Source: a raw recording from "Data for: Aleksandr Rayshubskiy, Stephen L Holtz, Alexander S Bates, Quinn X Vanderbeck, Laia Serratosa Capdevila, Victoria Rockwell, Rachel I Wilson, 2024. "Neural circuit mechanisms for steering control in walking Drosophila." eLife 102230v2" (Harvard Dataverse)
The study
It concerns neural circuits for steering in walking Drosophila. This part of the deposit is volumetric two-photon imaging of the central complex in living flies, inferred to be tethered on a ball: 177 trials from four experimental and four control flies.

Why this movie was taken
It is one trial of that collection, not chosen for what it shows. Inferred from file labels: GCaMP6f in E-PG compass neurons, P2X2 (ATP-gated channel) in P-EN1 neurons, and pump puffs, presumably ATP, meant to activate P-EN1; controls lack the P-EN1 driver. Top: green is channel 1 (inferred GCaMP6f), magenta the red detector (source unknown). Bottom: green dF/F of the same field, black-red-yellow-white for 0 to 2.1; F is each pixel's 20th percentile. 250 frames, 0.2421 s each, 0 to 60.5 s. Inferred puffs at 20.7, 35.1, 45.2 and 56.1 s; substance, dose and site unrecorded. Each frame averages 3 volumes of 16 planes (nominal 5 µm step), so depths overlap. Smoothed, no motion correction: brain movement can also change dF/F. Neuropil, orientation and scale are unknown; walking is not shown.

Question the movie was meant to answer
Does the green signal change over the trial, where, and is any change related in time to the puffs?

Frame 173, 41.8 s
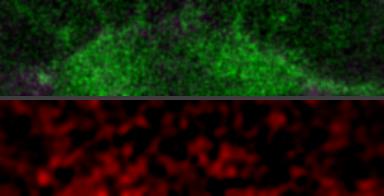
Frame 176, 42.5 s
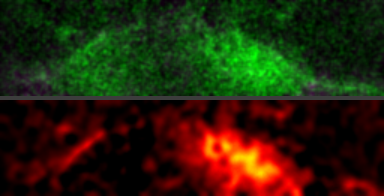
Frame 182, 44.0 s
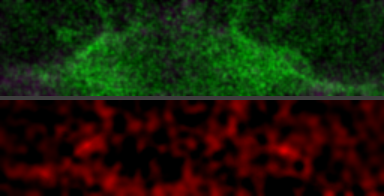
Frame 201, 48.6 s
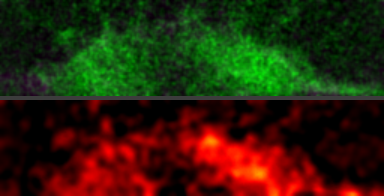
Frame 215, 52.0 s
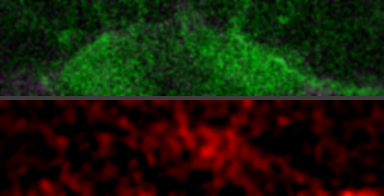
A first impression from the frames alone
A sharp crescent of strong calcium surrounds a silent lobe interior after the third puff, then gives way to a filled interior. At 46.7 s raw GCaMP6f shows a thin, very bright arc along the lateral border, joined to a bright basal strip, while the interior between them is at or below baseline. By 48.4 s the arc is gone and the lower interior is active. No other episode shows a shell this sharp. It stays after brain movement settles, so a displacement band is an unlikely explanation. The arc may be a tract, a boundary layer at another depth, cells outside the ordinary bump pathway, or one edge of the ring seen through overlapping planes. Direct or off-target ATP responses, including in non-E-PG cells, are possible guesses. The usual one-bump description does not predict a rim with a quiet core.

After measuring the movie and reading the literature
Thin bright arc joins puff-evoked compass activity
After one puff meant to activate P-EN1 cells, calcium rose at the lower edge of the imaged compass region and along a thin arc on one side while the lobe between them stayed quiet, and the lobe filled within three seconds; one other puff of nine in this fly gave a weaker but clear version.

What cannot be tested comes first. The planes are averaged, the ring may continue below the field and walking is hidden, so the identity of the arc and the start and end of any bump jump are inferred.

What is seen is solid. After the third puff the lower edge brightens to 2.54, a lateral arc to 1.92, and the interior stays between -0.07 and 0.02 for seven frames before filling. In-plane displacement explains at most 0.23 of the arc and 0.03 of the strip. The arc is standing anatomy, visible as a smaller peak before the puff. One of five other movies repeats it: trial 10 of the same fly, at less than half the amplitude. That makes 2 of 9 puffs in one fly; two movies of fly 17 and one of a driverless control show no crescent.

The likely cause is ordinary. The source paper reports that ATP on P-EN1 makes the E-PG bump jump and often return. Here basal activity rises by more than 0.25 after 8 of 9 puffs, more than shifted puff trains predict (p=0.043 and 0.021), after 10 of 10 in fly 17 (p=0.026 in each movie), and without relation to puffs in the control (3 of 7, p=0.62). The arc position responds more in 7 of 8 episodes with an active base and quiet interior than in any of 17 lobe bumps, where it still rises 0.10-0.49.

Several measurements limit this. Only 2 of 9 individual rises exceed the 95th percentile for their movie. Before both strong events the visible lobe was already at baseline, so I see activity appear, not leave one place and return. The basal peak holds near x=190 and then steps to about 268, with both sites active together: a handover, not the steady movement I first described. Frame-by-frame correlations of arc and base outside the event are weak or negative. This puff also had an unusually large red rise (1.38 against at most 0.16 for the other three), so a larger ejection or movement may have made it exceptional; trial 10's arc had 0.42.

Averaging in depth could itself have produced the picture of a rim around a quiet core, by laying separate ring positions or a tract side by side; the authors had to reslice their planes to see the ring. It could not have produced the calcium rise. A neurite bundle beside the extension is my first choice, since E-PG cells project to the gall, and a wedge rim at another depth my second. No passage I read describes the arc. It adds a small anatomical detail to a published effect.

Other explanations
1. In-plane displacement: about 0.02. Simulation gives at most 0.23 (arc) and 0.03 (strip) against 1.92 and 2.54. Focus change was not tested.
2. Direct or off-target response of other cells, or a stronger ejection recruiting extra cells: about 0.12. For: arc strong and one-sided; thin lines beyond it brighten (1.23); base and lobe are active together as two sites; the red channel rises by 1.38 after this puff (movie sd 0.52), against 0.16, 0.14 and 0.01 after the other three, so this puff was unusual, by larger ejection, movement or bleed-through. Against: trial 10's arc has a red rise of only 0.42, like its 42.9 s puff (0.41), which gave no clear arc; the driverless control shows no such arc (1 fly, 7 puffs); the paper places the pipette at the protocerebral bridge.
3. Red dye leaking into green: about 0.02. The red peak is at frame 189 and mostly gone by 191; the arc peaks at 194. Red over the arc itself does rise, 14.7 to 19.7.
4. Neurite bundle versus wedge rim: not separable without planes.

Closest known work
Nearest: PMC12279373 (opened by keyword), the source: puff-evoked E-PG bump jumps and returns in resliced sectors. Left as new: only the thin lateral arc, in 2 of 9 puffs of one fly. PMC5440168 (opened by keyword): E-PG bump, projections to bridge and gall, gall response to P-EN stimulation; no such arc in passages read. PMC9477501 (opened by keyword): each E-PG takes one wedge and projects to bridge and gall; anatomy. PMC6283239 (opened by keyword): cell-type catalogue. Green et al. 2019, cited for the stimulation method, was not found and not opened.

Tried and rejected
Steady travel of the basal signal: withdrawn, the centroid mixes two sites. Arc dark in lobe bumps: withdrawn. A visible jump out of the lobe at every puff: withdrawn. Frame-by-frame correlation of arc and base outside the event (0.41) and of ridge contrast and base (-0.30 here, -0.38 in trial 10) went against or only weakly for the link; contrast falls whenever the lobe is active, so episodes were compared instead. Trial 24 as negative control: uninformative. First script failed.

